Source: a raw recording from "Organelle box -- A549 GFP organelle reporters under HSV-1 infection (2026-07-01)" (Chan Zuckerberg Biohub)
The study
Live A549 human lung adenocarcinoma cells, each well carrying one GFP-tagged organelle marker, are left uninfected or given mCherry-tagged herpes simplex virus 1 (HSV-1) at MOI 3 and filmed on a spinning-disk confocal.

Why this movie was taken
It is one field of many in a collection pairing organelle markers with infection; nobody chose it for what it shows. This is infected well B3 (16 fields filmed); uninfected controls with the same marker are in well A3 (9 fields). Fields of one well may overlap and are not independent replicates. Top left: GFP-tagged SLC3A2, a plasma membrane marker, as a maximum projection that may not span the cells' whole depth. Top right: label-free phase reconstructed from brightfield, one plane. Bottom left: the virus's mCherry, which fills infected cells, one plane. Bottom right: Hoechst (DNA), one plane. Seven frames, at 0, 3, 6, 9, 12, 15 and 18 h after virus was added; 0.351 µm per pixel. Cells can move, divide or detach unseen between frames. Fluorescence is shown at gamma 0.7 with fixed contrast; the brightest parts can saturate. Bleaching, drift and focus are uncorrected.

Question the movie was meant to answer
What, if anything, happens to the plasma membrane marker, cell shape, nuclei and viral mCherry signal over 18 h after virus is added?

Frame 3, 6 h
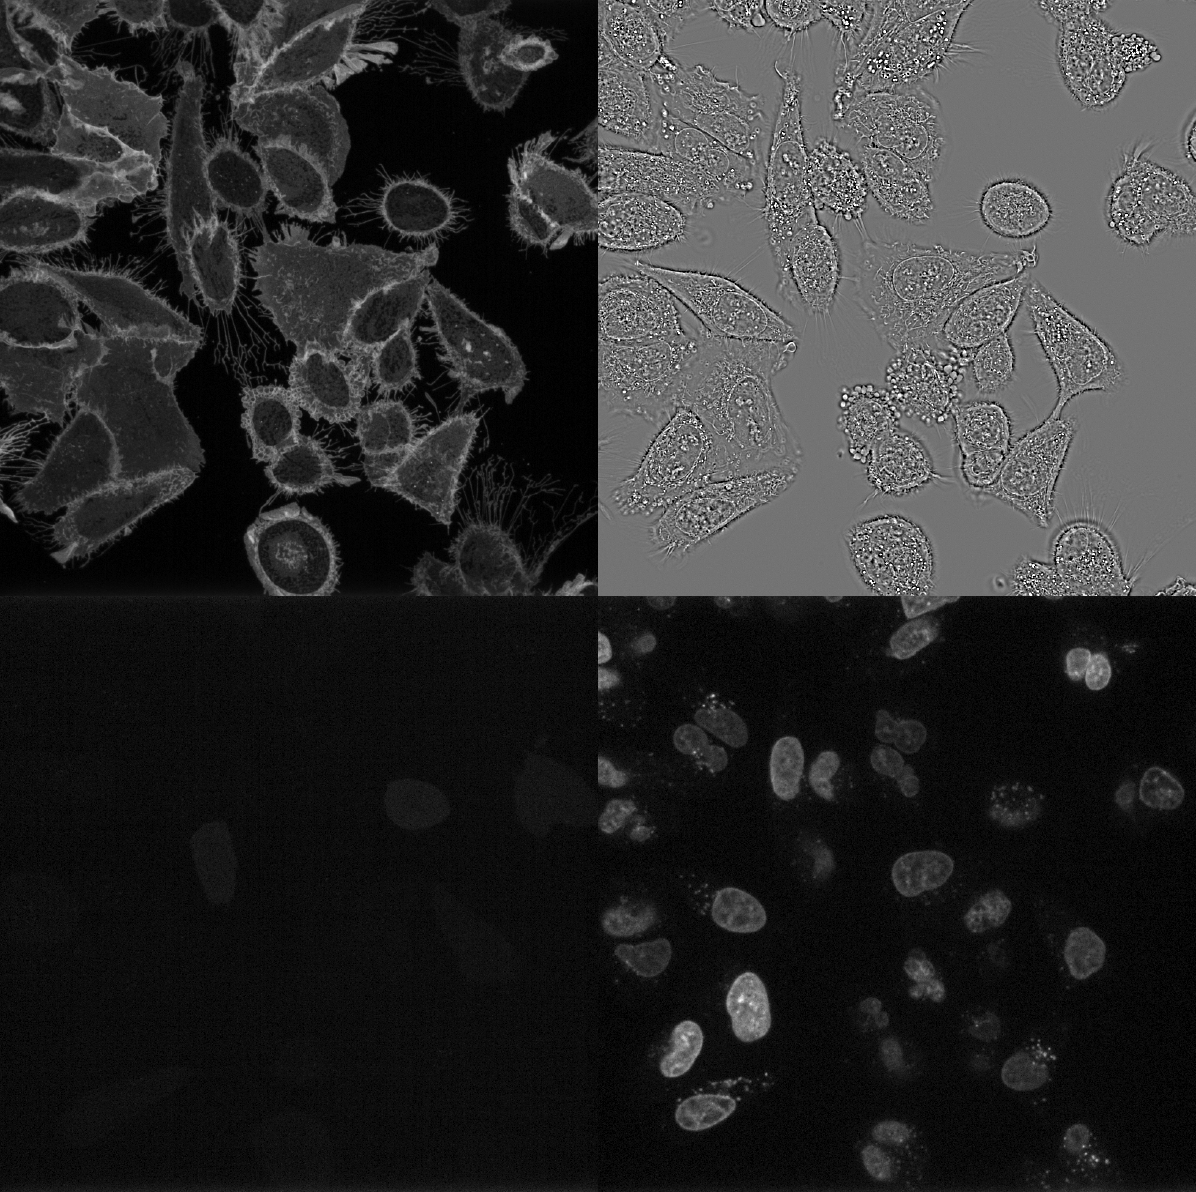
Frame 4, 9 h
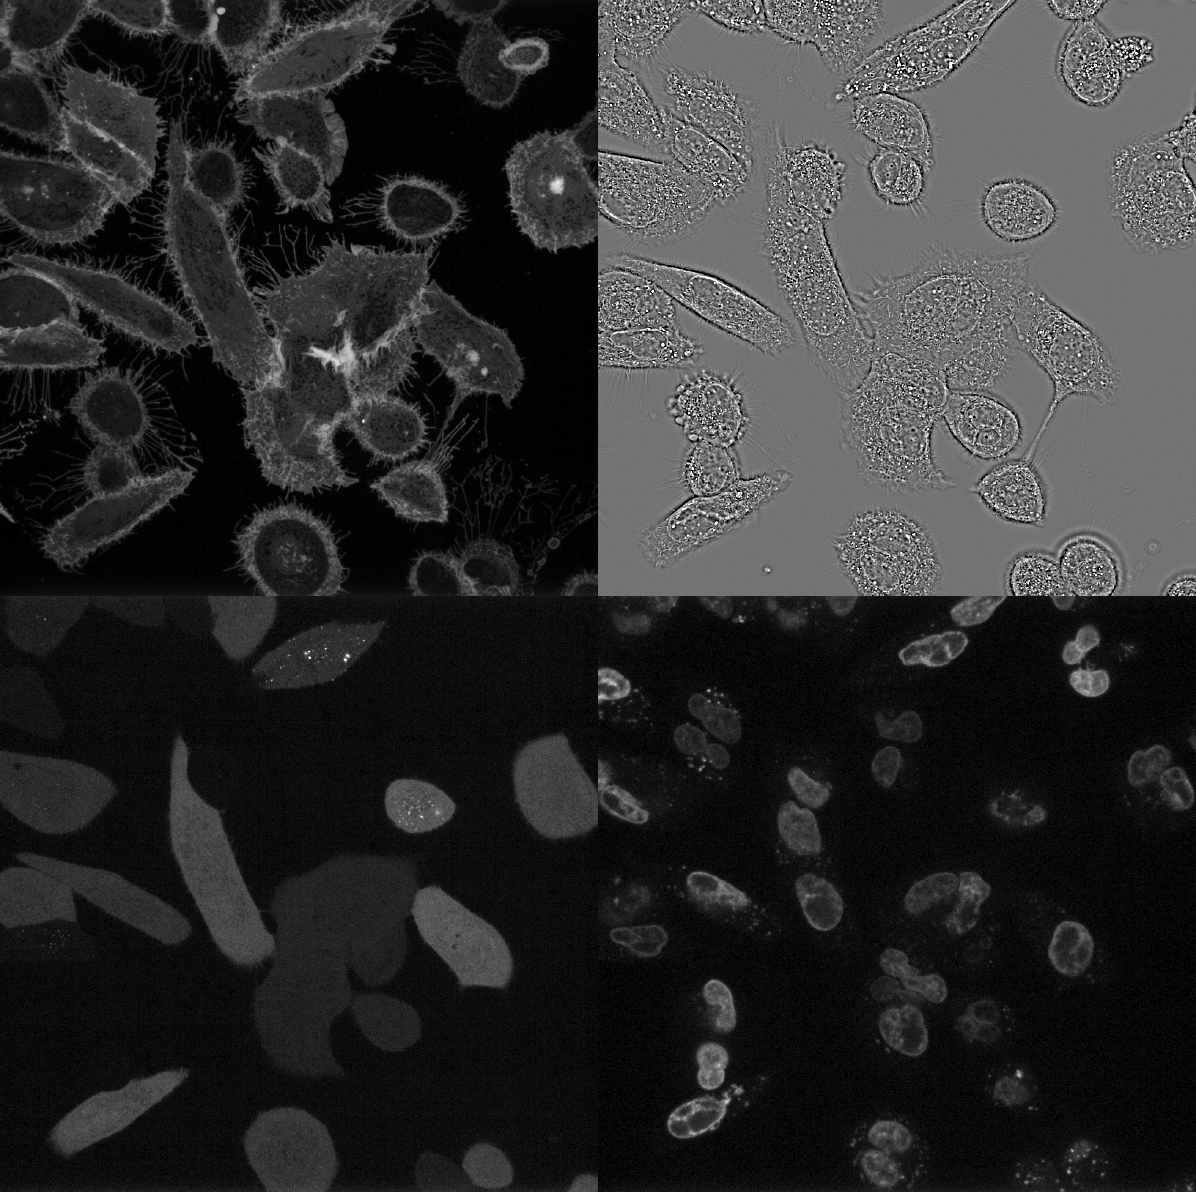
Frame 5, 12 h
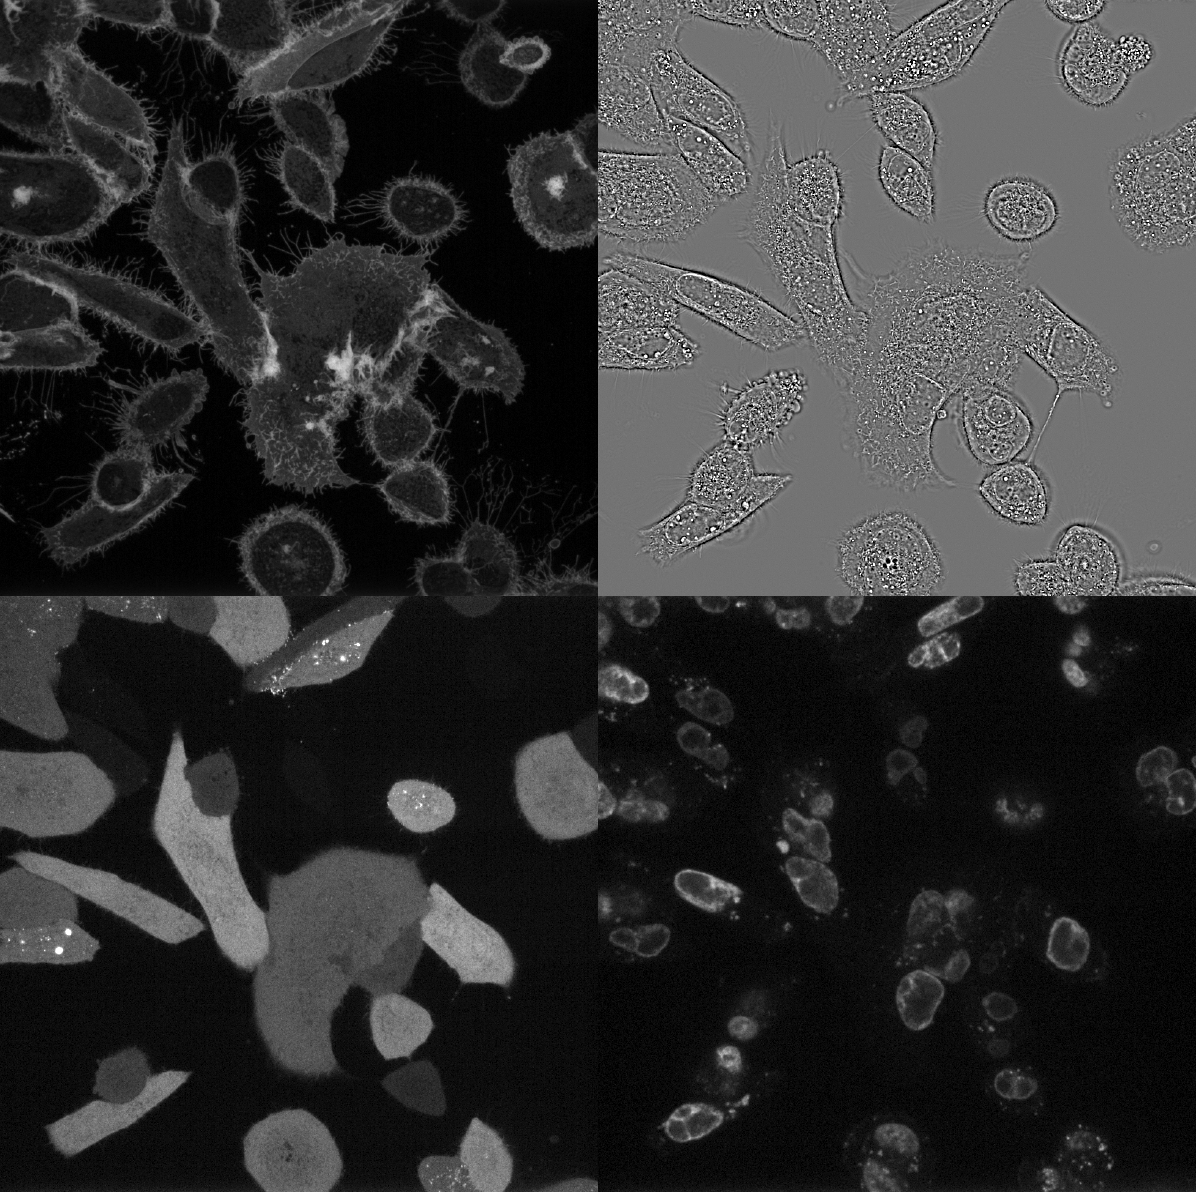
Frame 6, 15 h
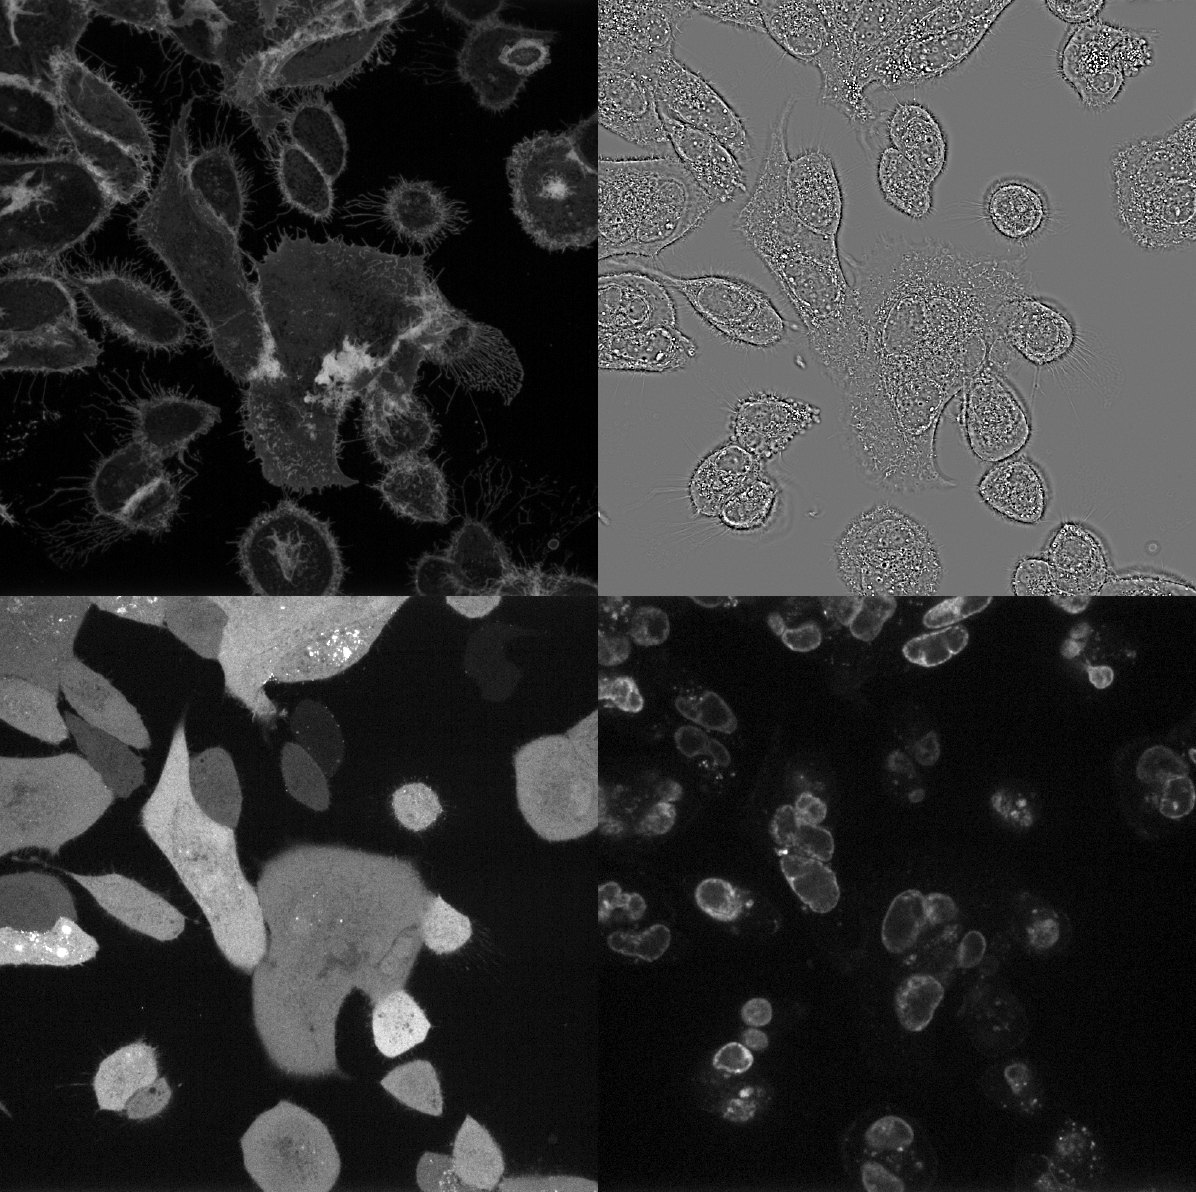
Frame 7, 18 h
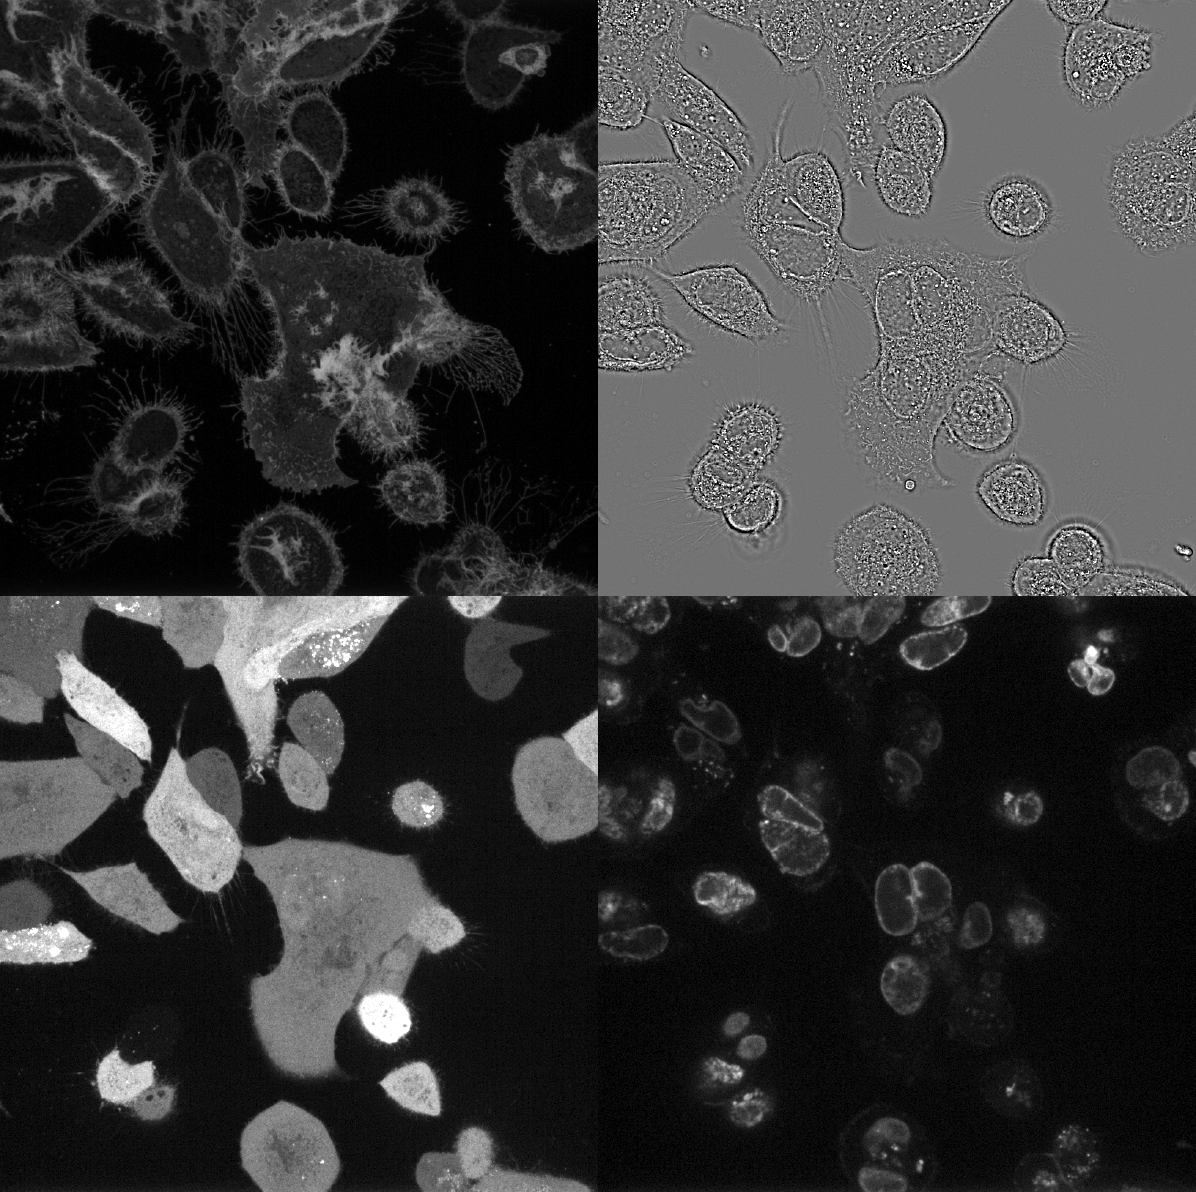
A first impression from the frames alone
Two probable syncytia touch for hours without merging, then the elongated one pulls away. The frames show a sharp mCherry step where these two bodies meet from 9 h to 15 h, and by 18 h the elongated one has withdrawn its long end. Both are themselves fusion candidates: one holds two nuclei in even mCherry, and the other lost internal borders and its parts brightened in step. HSV-1 glycoproteins are known to drive fusion at the surface of infected cells. The inference is that fusion competence is restricted in time or by contact, perhaps to an early window, to partners that still have receptor, or to particular junctions. Fusion may close once both partners express late viral proteins, for example through loss of entry receptors. Fusion itself is inferred from 3 h sampling.

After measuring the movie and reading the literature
Two neighbouring fused-looking infected cells stay separate
In one pair of herpes-infected lung cells, two bodies that each look like several fused cells touched from 9 to 15 hours without evening out their red contents and then largely separated, but staying separate is usual for touching infected cells in these films, so the pair cannot show that the ability to fuse shuts off.

The tests that would decide the interpretation, photobleaching for continuity and fusion per contact-hour against reporter age, cannot be run on seven frames 3 h apart. What follows supports the observation, not its proposed cause.

Viral mCherry fills the cytoplasm, so it can show whether two touching cells share one. With display gamma undone, the elongated cell was 2.6, 2.0 and 1.6 times brighter than the central mass at 9, 12 and 15 h. Between them the signal dipped 14-30 % below the dimmer side over 1-2 µm, with a membrane-marker ridge there. This is one pair, separate at 4 of 4 time points. By 18 h the long end had rounded up and left retraction fibres, but a small contact remained.

Both bodies are probably syncytia, by inference. At 6 h the elongated one was a bordered mCherry-positive cell beside a negative one; at 9 h it was one evenly red body with two nuclei. The core of the central mass came from several bordered cells and its upper and lower parts stayed matched within about 13 %, although one lobe keeps a seam. Against this, paired nuclei also occur in the uninfected field, and equal mCherry can be coincidence: a B_3_5 pair went from 3.9-fold to 1.05 and back to 1.3.

The claim that fusion competence closes is not tested by this pair. Across four fields of one well, 52 of 52 contacts at 12 h and 80 of 84 at 18 h had a local step, against 2 of 72 and 7 of 90 artificial cuts through single bodies. Contacts are found by their edges and merged cells leave none, so this is a base rate of separateness and not of fusion failure. It still shows that a non-merging pair needs no special mechanism. The hint of an early window rests on two inferred mergers at 6-9 h, and possible later mergers in the main field and B_3_5 speak against it without being proven. The falling ratio could suggest a leak, but an unmerged neighbour converges too.

The mCherry is a single plane, so projection cannot make the step or dip. The GFP ridge is a projection and may be protrusions above or below the contact, so flush membrane contact is unproven.

The record has no paper and is silent on fusion. The nearest paper opened, PMC5962101, says a syncytial gB mutant prefers uninfected neighbours, so restricted fusion between infected cells would be unsurprising. What is left as new is one live example.

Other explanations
1) Fusion competence closes with time or partner state: about 12 %. For: the two clearest candidate mergers (2 of 2) appear between 6 and 9 h, one with an mCherry-negative partner. Against: only two events and no count of opportunities; reporter-negative is not uninfected; later equalisations exist (main top strip 0.098 to 0.478 beside 0.518 between 12 and 15 h; B_3_5 lower body/arc ratio 6.45, 1.59, 1.02), unproven as fusion but not excluded.
2) No competent membrane contact, only interdigitated protrusions: about 30 %, compatible with the best explanation. For: 1-2 µm dip and protrusion-rich ridge. Against: the bodies stay this close along 14-19 µm at 12-15 h.
3) One or both bodies not syncytia: about 20 % each. For: paired nuclei also occur in the uninfected field (seen, not counted); equal mCherry can be coincidence, as a B_3_5 pair went 3.92, 1.52, 1.05, 1.32. Against: bordered cells at 6 h, even mCherry later.
4) Slow leak between the two: under 5 %. For: ratio falls 2.64 to 1.63. Against: an unmerged neighbour converges too (central/right 3.37 to 1.37).
5) Gamma, saturation, drift, projection or overlap artefact: under 5 %.

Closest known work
PMC5962101 (opened, passages), the nearest: states that syncytial gB.A855V HSV-1 prefers to fuse with adjacent uninfected cells, so its baseline fusion is higher at lower MOI, and that gK blocks fusion when co-expressed with gB, gD and gH/gL. Same: fusion depends on partner state. Differs: Vero cells, mutant or drug-treated virus, endpoint counts. Left as new: only a live example of two touching syncytium-like A549 bodies staying separate.
PMC12499918 (opened, passages): syncytial HSV-1 variants differ in entry-time fusion and in superinfection exclusion, which it calls somewhat independent of syncytium formation. Differs: Vero, mutants, no paired contacts.
PMC4810564 (opened): most infected cells exclude a second virus by 2 h, by a gD-independent route; cites gD-driven receptor loss. Differs: virus entry, not cell-cell fusion; 2 h precedes the 6-9 h mergers here.
PMC9241892, PMC10892784, PMC8472851: search openings only, not opened.

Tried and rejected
Blur or overlap as cause of the step: rejected by the dip and GFP ridge. Falling ratio as a leak: rejected, an unmerged neighbour converges too. Equal mCherry alone as proof of fusion: rejected, a B_3_5 pair equalises, keeps a membrane ridge and diverges again. Late equalisations as late fusion: left open. Automatic count as a fusion rate: rejected, because it needs an edge to find a contact. Field overlap: the patch correlation (0.58-0.73) was similar for all pairs and had no positive control, so it does not settle overlap. My first draft carried a muddled pooled count (49 of 53); it is withdrawn.

